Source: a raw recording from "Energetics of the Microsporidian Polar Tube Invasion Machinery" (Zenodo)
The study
The authors film live spores of the microsporidian Anncaliia algerae in a polar tube firing (germination) assay. Methylcellulose, at 0, 0.5, 1, 2, 3 or 4%, raises the viscosity of the surrounding medium; 0% is the control.

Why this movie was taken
It is one of several single-spore recordings at 4%, the highest concentration, collected so that firing can be compared across viscosities. It is a single greyscale transmitted-light view (exact contrast method uncertain) with no fluorescent marker: brightness reflects refraction and focus. The field is 32.9 by 43.6 µm (0.1524 µm per pixel), with 221 frames 7.59 ms apart (about 132 per second), covering 1.67 s. Even spacing is assumed because some file timestamps lag and then bunch up. Time 0 is only the clip start; the germination trigger, its timing and the temperature are unknown. The authors cropped the clip in space and time around one spore, but many spores are in view, other spores' tubes may be too, and no label marks the intended spore. The file name suggests it is one of several crops from a longer acquisition. Light smoothing and a fixed contrast curve that boosts faint detail were applied; all frames were kept.

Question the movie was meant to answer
In this highly viscous medium, does a spore fire its polar tube during the clip, and if so, when, along what path, how far and how fast?

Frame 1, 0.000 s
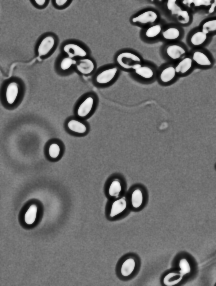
These are spores of Anncaliia algerae, a microsporidian that infects a host cell by shooting a hollow tube into it. Work on microsporidia shows that each dormant spore packs the infectious sporoplasm and a coiled polar tube, anchored at the anterior end, inside a stiff protein and chitin wall. On germination, pressure is thought to build, probably through osmotic swelling of the posterior vacuole. The tube then bursts out at the apex, turning inside out as it lengthens, and the sporoplasm is driven through it. Here 4% methylcellulose raises the drag outside the tube, so the experiment asks whether firing still succeeds, and how far and how fast it goes.

The population is already mixed. Most spores are bright and evenly refractile, consistent with dense, unfired contents, although brightness alone cannot prove dormancy. Others have dark gaps inside, which may be vacuoles or space left by lost contents. Some tubes are already out: one trails from a spore at the upper left, and a fainter one runs from near the upper-left cluster toward a small body, possibly expelled sporoplasm. A third faint filament lies beside the lower-right pair. A single frame cannot tell whether any of these is still extending, nor which spore will fire.

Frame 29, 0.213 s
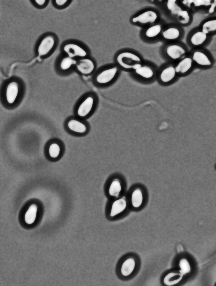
Firing has begun in the upper spore of the lower-right pair. A short, stubby projection now extends from its upper end, where nothing protruded at the start. A faint bump first shows at about 0.19 s, and by 0.213 s it reaches roughly 1.3 µm beyond the spore's dark rim. That implies an average of about 50 µm per second over this first step, a rough estimate because the rim hides the exit point. This is probably the polar tube breaking through the anterior cap and starting to turn inside out, so pressure can open the spore and push the tube into 4% methylcellulose. The spore body stays bright with no obvious change in shape, so most of its contents are probably still inside.

The three tubes noted earlier keep their shape and length, and the possible sporoplasm stays put, so those discharges have probably finished. The older filament beside this pair is separate from the new tube.

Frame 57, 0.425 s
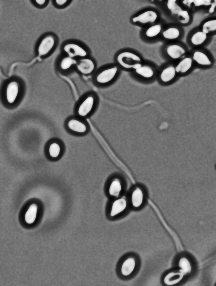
The spore has fired most of its visible tube in about 0.2 s, so 4% methylcellulose does not stop discharge. Extension starts slowly, at roughly 40 µm/s until 0.251 s, then averages about 180 µm/s to 0.281 s and about 350 µm/s to 0.319 s. It drops to roughly 240 µm/s by 0.357 s and about 70 µm/s by 0.387 s, when the tip slips into the dark rim of the upper-left cluster with about 32 µm exposed.

The tube runs past the middle group of spores and the next pair without displacing them, then hooks beside the upper-left cluster. The laid-down tube largely keeps its track while the tip advances, which supports eversion at the tip: new tube is probably carried up inside and turned out there, so little of the outer wall has to slide through the viscous medium.

The braking could mean that most of the tube has everted, pressure is falling, or the cluster obstructs the tip; because the cluster's rim now hides the tip, further growth there cannot be excluded. The spore stays bright and no droplet appears at the tip, so sporoplasm delivery is not yet evident.

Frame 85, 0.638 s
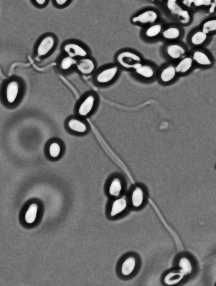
The firing spore is still everting its tube, only far more slowly. By 0.455 s the tip comes out from the cluster's dark rim, about 3 µm beyond where it vanished at 0.387 s, so it kept advancing behind the cluster at roughly 50 µm/s. By about 0.48–0.49 s it reaches the apex of the already fired upper-left spore. It then crosses that spore's old tube and creeps on, probably at 20–30 µm/s or less, with little further gain after about 0.57 s. The exposed tube is now close to 40 µm long. The cluster may have deflected the tip but did not stop it.

Between about 0.57 and 0.638 s, the bend below the cluster straightens and the far end shifts sideways, away from the spore apex. The tube is therefore flexible and not fixed in place; stored bending, tension or internal flow could drive this. The slowdown fits eversion nearing completion or falling pressure against drag. The spore stays bright and no droplet appears at the tip, so delivery is still unseen.

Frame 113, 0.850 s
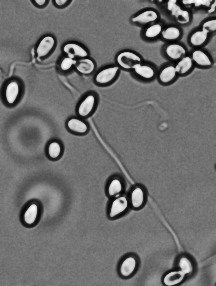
The newly fired tube has nearly stopped lengthening and is mainly changing shape. Its far end swings back beside the apex of the upper-left spore, moving roughly 1 µm in 0.2 s, too little to separate pivoting from a last trace of eversion. The dip in the tube between that apex and the cluster flattens, while the stretch below the cluster, straight at 0.638 s, bows by 0.744 s and looks kinked by 0.850 s. Slack is therefore probably being redistributed along a flexible tube as internal pressure falls or elastic bends relax against the viscous medium.

Delivery remains unproven: no droplet appears at the tip, and the firing spore stays bright. The tube also looks narrower, but a focus shift across the field could cause this, so it is not evidence of emptying.

The older faint tube can now be followed almost to the small body, so the two are probably connected. Whether that body is expelled sporoplasm or the tube's own end remains open.

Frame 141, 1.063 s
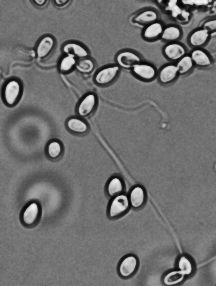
Fast discharge is over, but the far end may still be everting slowly. The tube keeps its route past the spore groups with no measurable new length there, and the kink below the cluster eases, as a flexible tube might relax against the methylcellulose.

The one possible biological change is beside the upper-left spore's apex. The elongated bright end becomes a compact spot, probably where the tube turns steeply through the plane of focus. From about 0.93 s a faint outline runs on from it, away from that spore, and reaches roughly 2–2.5 µm by 1.063 s. It looks like a continuation of the tube lengthening at around 10–20 µm/s. Focus is drifting at the same time, so a tube end already lying there may simply be coming into view, and the outline does not establish delivery of sporoplasm.

That drift also explains why dark inclusions sharpen in several unfired spores and the older small body shrinks to a bright point; neither shows new germination or a change in the sporoplasm. The firing spore remains bright, with no clear emptying.

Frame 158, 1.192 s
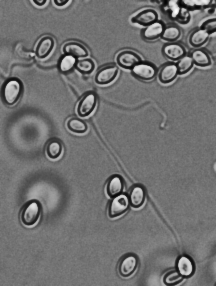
The fired tube stays at rest along its route past the spore groups, but its far end seems to keep creeping into a curl. Beyond the upper-left spore's apex, the faint outline, which ran nearly straight at 1.063 s, now turns upward into a curved, hook-like edge about 2–3 µm across, still rooted at the same bright spot. A slowly everting tube end would do this, so some driving pressure may remain; a field-wide focus shift sharpens the hook at the same time, so part of the change is optical. A droplet margin is the other possibility, and sporoplasm delivery remains unproven. The abrupt change in the spores' rims and interiors is that focus shift, not a burst of germination.

The shift helps separate structure from optics. The older tube now runs continuously into a small hooked end, so its "small body" may be a bent tip or small residue rather than sporoplasm.

Several spores that had dark gaps now look more evenly filled, so those gaps were a poorer guide to lost contents than I first suggested. Equally, the firing spore's brightness cannot show whether it has emptied.

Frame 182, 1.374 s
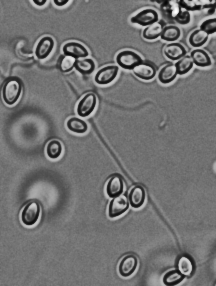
The far end of the fired tube now looks like a curled tube, and it is starting to swell. Beyond the upper-left spore's apex, the bright spot resolves into a strand running into an open hook. The hook's tip appears to gain about 0.5 µm by about 1.28 s and then holds, which favours a slowly everting tube end over the margin of a sporoplasm droplet, although focus is still drifting. In the last frames, by about 1.37 s, the tip broadens to roughly 1.1 µm, its small dark centre fills in and a dark halo forms around it. Cargo may be collecting at the tip, so delivery may be beginning, but focus alone could exaggerate so small a change.

Along the rest of its route past the spore groups the tube shows no new length or movement.

The firing spore dims and its interior looks more textured, but unfired-looking neighbours change the same way as focus drifts, so this is not evidence of emptying. The older tube's terminal stretch fades while its tip stays in place, so that tube probably bends out of the focal plane. No other spore germinates.

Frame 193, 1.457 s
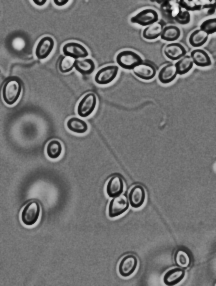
The firing spore now appears to deliver its sporoplasm, about 1.2 s after firing began and long after fast extension ended. The swelling at the hooked tube end beyond the upper-left spore's apex grows smoothly from about 1.1 µm at 1.374 s to 1.7 µm at 1.427 s. By about 1.44 s it is a bright, round body, which levels off near 1.9 µm, probably the sporoplasm rounding up as it leaves the tube. In another microsporidian, Nosema bombycis, sporoplasm likewise appears as a droplet held at the tube's tip and measures about 1.5–2 µm (PMC10865828).

Between 1.427 and 1.442 s the tube becomes thin and faint along its whole length, as expected if cargo had been distending it; emptied tubes are narrower than loaded ones in other species (PMC10865828, PMC10931468). It also pulls straight below the cluster. The firing spore starts to creep toward the tube from about 1.39 s, while the droplet is still filling, then moves roughly 0.7 µm in those two frame steps, about 1.1 µm in all, and takes on a narrower-rimmed, fainter-bodied form. Neighbouring spores and older tubes barely change, so a field-wide focus shift is unlikely. The emptying tube probably recoils elastically, taking up slack and tugging the spore, although the spore may also tilt.

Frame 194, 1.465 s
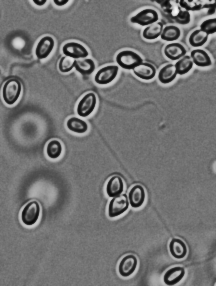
The emptied tube is now hauling its own spore along. The firing spore sits about 1.7 µm closer to the middle group than in the frame before, while nearby spores stay put and the sporoplasm-like droplet does not advance, so this is a local pull rather than flow or drift. The tube remains straight, and the stretch between the spore and the middle group shortens by about the distance the spore travels. The tube is therefore probably recoiling elastically as internal pressure and cargo leave it. Drag along its length, and perhaps contact with the spore groups, would hold the far side, making the spore the part that moves.

The speed cannot be read from this step. Focus across the whole field jumps far more than between neighbouring frames just before, so more than one frame interval has probably passed, and the nominal 220 µm/s is too high.

The spore also regains a thick dark rim like its neighbours', so the narrow-rimmed look at 1.457 s was probably tilt or a change in height. The focus jump accounts for the older tube's hooked end fading.

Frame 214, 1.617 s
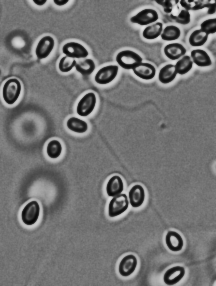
The emptied tube keeps reeling in its spore at a gentle pace. The spore moves another 1.2–1.3 µm toward the middle group, averaging about 8 µm/s, and the straight tube between them shortens by about the same amount while neighbouring spores hold position. Lasting tension in the tube wall, working against drag on the spore in the methylcellulose, would give this slow glide.

The pull does not weaken during this stretch: it quickens from about 6 µm/s in the first half to about 10 µm/s in the second. Resistance may ease as the spore draws clear of its lower neighbour, or the spore may swing into a slimmer attitude, but neither is shown. The apparent slip back of about 0.3 µm at 1.594 s lasts one frame and is not a rebound: focus across the field slips back with it, so that frame belongs earlier, near 1.54 s. One other frame, at 1.495 s, is misplaced in the same way, and with both put back the advance is smooth.

The sporoplasm-like droplet stays at the tube's far end, so delivery seems complete. The firing spore's interior becomes clearer as several neighbours darken, which fits emptying, although tilt or focus could contribute.

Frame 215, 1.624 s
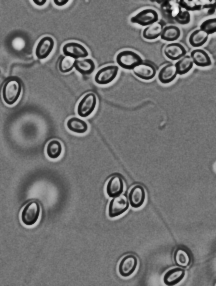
The spore appears to jump about 2.7 µm back from the middle group in one step, nominally about 360 µm/s, but this is probably a frame out of order rather than a reversal of the recoil. A limp, emptied tube could hardly push a spore that fast through 4% methylcellulose, and inertia cannot matter at this scale. The position is close to where the spore sat at 1.457 s, its narrower-rimmed, fainter-bodied look has returned, and the older tube's hooked end is visible again. The tube stays straight, and its stretch to the spore lengthens to match. Neighbours hold position, and their focus matches 1.457 s rather than the frame just before. Genuine stretching of the tube by an unseen force is therefore very unlikely.

The droplet remains at the tube's far end, so this moment still follows apparent delivery. The frame probably falls just after 1.457 s, inside the abrupt step seen then, which supports a recoil that began more gradually than that step suggested.

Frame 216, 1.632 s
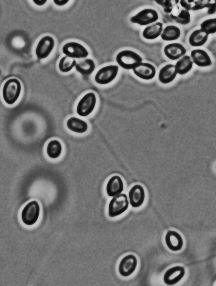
The fired spore is back at its reeled-in position near the middle group, so the emptied tube has probably held its shortening and the spore never truly retreated. The spore moves about 2.8 µm toward that group in one step, nominally 370 µm/s, cancelling the previous jump, while the tube stays straight and its last stretch shortens to match. It ends slightly beyond its place at 1.617 s, by about 0.1 µm, so the slow pull continues. Its thick rim also returns, and neighbouring spores keep their places. Such an out-and-back excursion is implausible for a slack tube in 4% methylcellulose, which strengthens the view that the 1.624 s frame belongs earlier, near 1.457 s. The recoil of roughly 3 µm since then stands.

The droplet remains at the tube's far end. The fired spore now has a clear, bright interior, as does its lower neighbour, beside which the older filament runs, while several unfired-looking spores darken. That would fit two emptied shells, but the lower neighbour's interior cleared as focus moved, so it is not proof.

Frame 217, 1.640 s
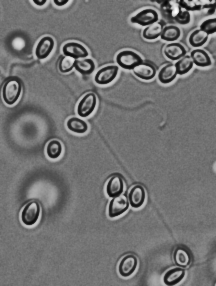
The fired spore probably did not move away again: it appears about 2.8 µm farther from the middle group, nominally over 360 µm/s, reversing the previous step almost exactly. A second such reversal makes real motion still less likely, because neither a slack tube nor inertia could swing a spore back and forth every frame in 4% methylcellulose. The field switches with it: the older tube's hooked end reappears and neighbouring spores' interiors change, while their positions hold. The spore sits only about 0.1 µm further along its inward path than at 1.624 s, so these two frames probably follow each other in the earlier part of the recoil, and the clip's end interleaves earlier and later moments.

The tube stays straight and the sporoplasm-like droplet remains at its far end, so both states follow apparent delivery. The likely story is still one recoil, with the emptied tube shortening and pulling its spore inward. The lower neighbour's clear interior has also darkened, so that clarity depends on focus and is weak evidence of an emptied shell.

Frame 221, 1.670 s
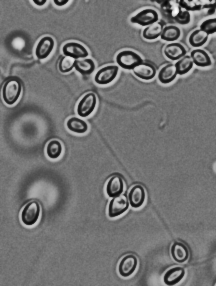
The emptied tube is steadily drawing its spore inward. Over 0.03 s the spore advances about 0.8 µm toward the middle group, a little in every frame, and the straight tube between them shortens to match. It also pulls away from its lower neighbour, while the other spores hold position and the sporoplasm-like droplet stays at the far end. Elastic recoil against methylcellulose drag remains the likeliest cause, though lingering suction or flow inside the tube is possible.

The recoil speed here is roughly 25–30 µm/s if these frames are consecutive and evenly spaced, and slower if some are missing. The positions fall between those at 1.457 and 1.465 s, so this stretch probably belongs in that gap. The abrupt step there then becomes a quick glide just after delivery, followed by the gentler 6–10 µm/s pull. Some frames probably still lie unseen between the two, because focus and spore position do not quite join up. In Vairimorpha necatrix too, the tube shortens after its cargo has emerged (PMC10931468). The rim darkens gradually along the way, suggesting that the spore tilts or changes height as it is pulled.

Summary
*Anncaliia algerae* spores infect by pressure-driven eversion of a coiled polar tube, through which the sporoplasm passes. Some spores here had already fired. One lower-right spore opened its apex at about 0.19 s, and its tube lengthened while the laid-down part largely kept its track, consistent with eversion at the tip. The tube passed two spore groups without displacing them, bent beside a third without stopping, and gained little length after about 0.57 s. It then bent and relaxed, while its far end seemed to creep on into a small hook, although focus drift clouds this. Between about 1.37 and 1.46 s a round body, finally about 1.9 µm across, formed at the hook's tip, probably the sporoplasm, as the whole tube became thin and faint. The thinned tube straightened and shortened, drawing its spore inward by about 4 µm, probably by elastic recoil. Late frames are out of order and some seem missing. Put back in order, they show one smooth inward pull, quick at first (up to about 30 µm/s) and then about 6–10 µm/s.

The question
Yes: a spore fires in 4% methylcellulose. The movie answers this clearly for occurrence, onset and path, and partly for length and speed. Emergence is seen at about 0.19 s. The tube runs past the middle group and the next pair, then beside the upper-left cluster to the fired upper-left spore's apex (by about 0.48 s). Exposed length is close to 40 µm at 0.638 s and perhaps 42 µm with the hook, a projected estimate partly hidden by spore rims. Speed starts near 40 µm/s, averages about 350 µm/s at its fastest (0.281–0.319 s), falls to about 50–70 µm/s beside the cluster, and to 20–30 µm/s or less before 0.57 s. Apparent delivery is complete by about 1.44–1.46 s. One spore cannot show viscosity's effect.

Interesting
The droplet appears about 0.9 s after extension nearly stops. A pause while sporoplasm travels is known in *Vairimorpha necatrix* (PMC10931468). A spore filmed without methylcellulose in this dataset also waits about 1 s, while its hooked tip slowly lengthens, so the delay need not come from the thick medium. I am fairly confident of the delay, less so of the droplet's identity. Label sporoplasm membrane or nuclei and track them with reliable timestamps at several viscosities.

The tube thins along its length as the droplet rounds up, then shortens and pulls its spore. Loaded tubes are wider than empty ones (PMC10865828, PMC10931468), so cargo and pressure may keep the wall stretched, storing elastic energy. The control spore's tube also thins and straightens, and its spore shifts slightly. The pull is fairly certain, its cause moderate and its speed approximate. Measure width and length with a fluorescent tube-protein label at fixed focus, and test stiffness by micromanipulation.

The tube passes a spore cluster by bending, then redistributes slack after growth nearly stops. A flexible, tip-growing tube could thread around obstacles on the way to a host cell. Bending is clear, but obstacle-driven steering is only suggestive, since the tube may bend in three dimensions and the control tube hooks with no spore in its way. Fire spores toward microfabricated posts and image in three dimensions.

